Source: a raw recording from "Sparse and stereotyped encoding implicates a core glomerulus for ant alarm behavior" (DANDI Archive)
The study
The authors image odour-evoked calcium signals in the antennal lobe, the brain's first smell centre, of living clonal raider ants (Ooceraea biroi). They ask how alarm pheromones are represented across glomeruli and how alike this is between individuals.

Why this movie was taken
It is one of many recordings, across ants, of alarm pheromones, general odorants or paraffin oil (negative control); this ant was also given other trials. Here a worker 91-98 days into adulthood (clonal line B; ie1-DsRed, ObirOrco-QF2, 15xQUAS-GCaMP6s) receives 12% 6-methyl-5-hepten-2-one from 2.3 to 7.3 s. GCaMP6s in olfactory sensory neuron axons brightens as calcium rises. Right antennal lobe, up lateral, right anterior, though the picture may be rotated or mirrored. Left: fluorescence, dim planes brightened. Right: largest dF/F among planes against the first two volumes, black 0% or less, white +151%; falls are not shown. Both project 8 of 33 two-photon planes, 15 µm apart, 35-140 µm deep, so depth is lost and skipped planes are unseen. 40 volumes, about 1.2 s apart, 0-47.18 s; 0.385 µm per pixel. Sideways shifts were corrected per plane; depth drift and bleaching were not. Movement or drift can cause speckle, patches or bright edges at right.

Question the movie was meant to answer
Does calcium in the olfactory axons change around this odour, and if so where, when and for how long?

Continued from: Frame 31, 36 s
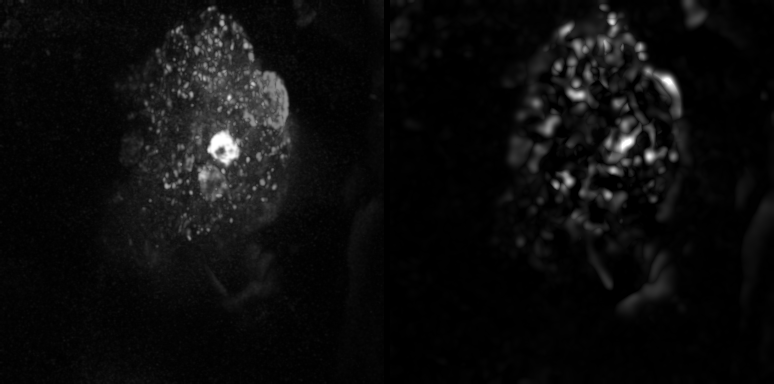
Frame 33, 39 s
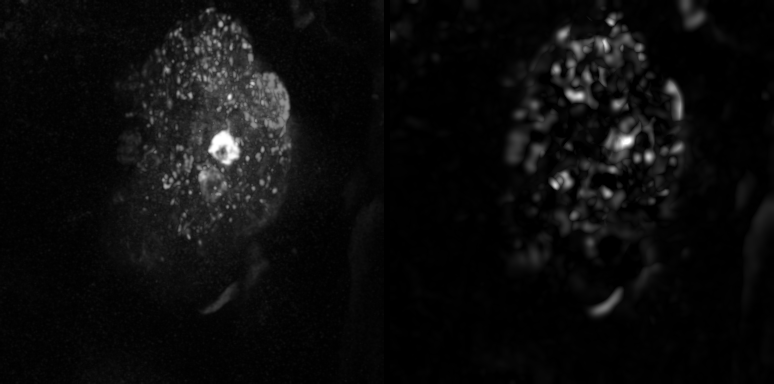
The brain probably held nearly still at 38 s and pulsed again by 39 s, while the upper bright glomerulus keeps most of its raised brightness about 31 s after the odour ended. The first volume changes little, apart from a slightly stronger band along the lobe's edge. By 39 s that band has faded and the bright arc on the lobule's rim has shortened and dimmed. Outside the lobe, a compact curved band replaces the straight and bent processes, as it did at 19 and 27 s. Calcium leaving axons at the lobe's edge would not exchange that tissue.

A faint patch near the opposite lower margin may be the ring returning, but it is too weak to identify. The streak flanking the upper bright glomerulus dims only slightly, and the blocky patch opposite the lobule stays weaker than at its brightest. Both fit partial displacement from baseline. The glomerulus's own sustained brightness is a separate change, since it also survived the near-baseline view at 35 s.

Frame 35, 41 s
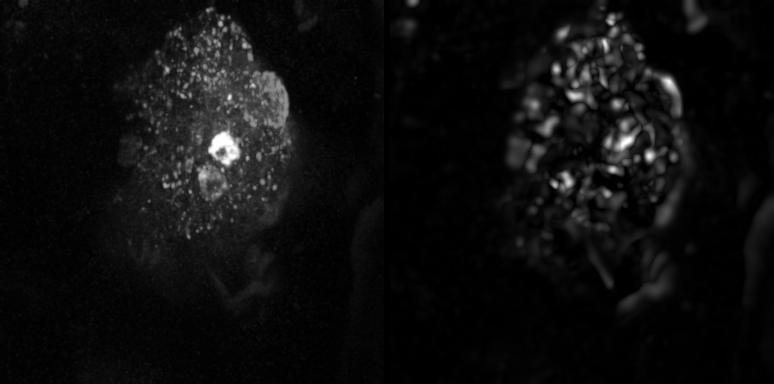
The brain has probably pulsed again, and the upper bright glomerulus is still brighter than at rest almost 34 s after the odour ended. At 40 s the straight and bent processes replace the compact curved band outside the lobe, and they stay at 41 s. The bright arc lengthens over the upper end of the lobule's rim, while the band along the lobe's edge and a smooth elongated patch below the lobule return faintly, then strengthen. The patch also accompanied the straight process at 17 s, so the lobe has probably revisited a similar position.

The lower bright glomerulus looks fuller and better outlined by 41 s, which alone might suggest firing in its axons. Yet most of it stays dark in dF/F, so it has probably regained part of its baseline brightness as its slice returned, rather than gained calcium above rest. The streak flanking the upper glomerulus and the blocky patch opposite the lobule change little.

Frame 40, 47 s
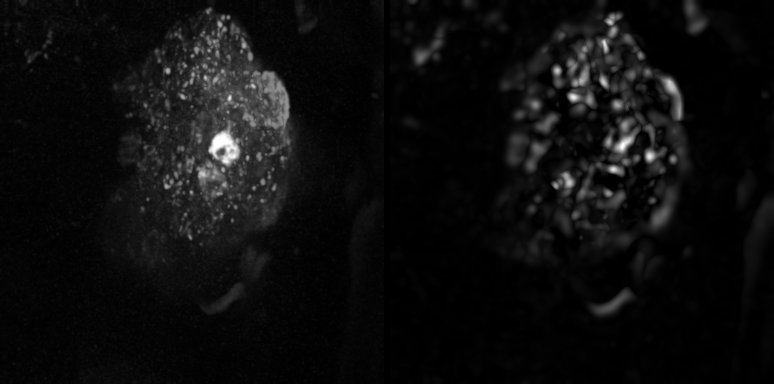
The upper bright glomerulus ends the recording still brighter than at rest, almost 40 s after the odour stopped, though it has dimmed slightly since 41 s. If this is calcium in its sensory axons, it far outlasts the stimulus and is only beginning to clear; bleaching or a changing slice could add to the decline.

The brain is probably still pulsing in depth. The smooth patch below the edge lobule fades at 42 s, returns strongly at 44 s, weakens by 46 s and brightens again at 47 s. Meanwhile, the compact curved band outside the lobe gives way to the straight and bent processes, then comes back. The final pairing of patch and curved band resembles 5 s, so that pairing does not need odour. At 46 s a small branched structure appears well outside the lobe, so surrounding tissue is also shifting. The lower bright glomerulus becomes more uneven, while the streak flanking the upper one and the blocky patch opposite the lobule barely change.

Across the trial, two places changed in ways that movement explains poorly: the small tip-side patch rose during the odour and had faded by 15 s, and the upper bright glomerulus brightened from 10 s and stayed bright. Motion or unshown planes could hide other weak or brief responses.

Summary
Olfactory sensory neurons carry odour signals from the antenna into glomeruli of the antennal lobe. Firing admits calcium into their axon terminals, which GCaMP6s reports and which drives transmitter release. At 0 s the lobe showed two bright probable glomeruli, a rounded edge lobule and many puncta. From 1 to 2 s, around odour onset, the brain probably shifted in depth: rims and flecks changed across the lobe, along with tissue outside it. During the odour (2.3 to 7.3 s), a smooth patch below the lobule was present at 2, 5 and 7 s and absent at 4 and 6 s. It came and went without odour too, for example at 15, 17, 25, 41 and 47 s, as straight or bent processes outside the lobe alternated with curved bands. Beneath this movement, a small tip-side patch, across the lobe from the lobule, brightened from about 4 to 5 s, held through 7 s and had faded by 15 s. The upper bright glomerulus hardly changed during the odour, then brightened from about 10 s, levelled off near 20 s and was still raised at 47 s. The lobe nearly regained its baseline position at 35 s, when almost all other dF/F collapsed, then jumped away at 36 s. Muscle contraction or haemolymph pumping probably moved it, but neither was seen.

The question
Probably yes, in two places, although most of the displayed change is movement. The tip-side patch, about 8 by 15 µm, rose from roughly 30% to 55% dF/F between 4 and 6 s, and fell to about 10% by 15 s. It held while the smooth patch switched on and off, and it was much brighter than at later times when the lobe sat in a similar position. A patch at nearly the same place brightened during the odour in this ant's two other ketone trials, so this is probably odour-evoked calcium. The upper bright glomerulus began brightening 2 to 3 s after the odour ended, and was about a quarter brighter than at rest in the near-baseline view at 35 s. The same delayed rise occurred in both other trials. It is probably a real fluorescence change, but its link to the odour is less certain, because no odour-free trial was available to exclude a cause timed to the recording. The rise at 2 s was mostly rims and flecks, and the odour-free jump at 36 s favours movement there. Other weak or brief responses could be hidden by motion or lie in unshown planes.

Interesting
First, the upper bright glomerulus brightens only after the odour and stays bright for over 30 s. Lingering ketone, prolonged firing or a rebound at offset could cause it; fly sensory axons can show a different activity pattern after an odour than during it (PMC5960692). I am fairly confident of the brightening, less so of its cause. Paraffin-oil trials, longer recordings and trials with the antenna removed could separate these.

Second, the lobe repeatedly revisits similar positions, often switching in successive volumes. This could reflect rhythmic pumping or muscle activity; I am fairly confident of the movement, not its cause. Faster imaging with a calcium-insensitive axon label, alongside video of the heart and muscles, could test this.

Third, sharp puncta fill the lobe, whereas the edge lobule is smoother. They may be axonal varicosities, indicator aggregates or autofluorescent granules in this fairly old worker. The contrast is clear, its meaning uncertain. Comparing young and old workers, with and without GCaMP6s, and staining for presynaptic proteins could distinguish them.

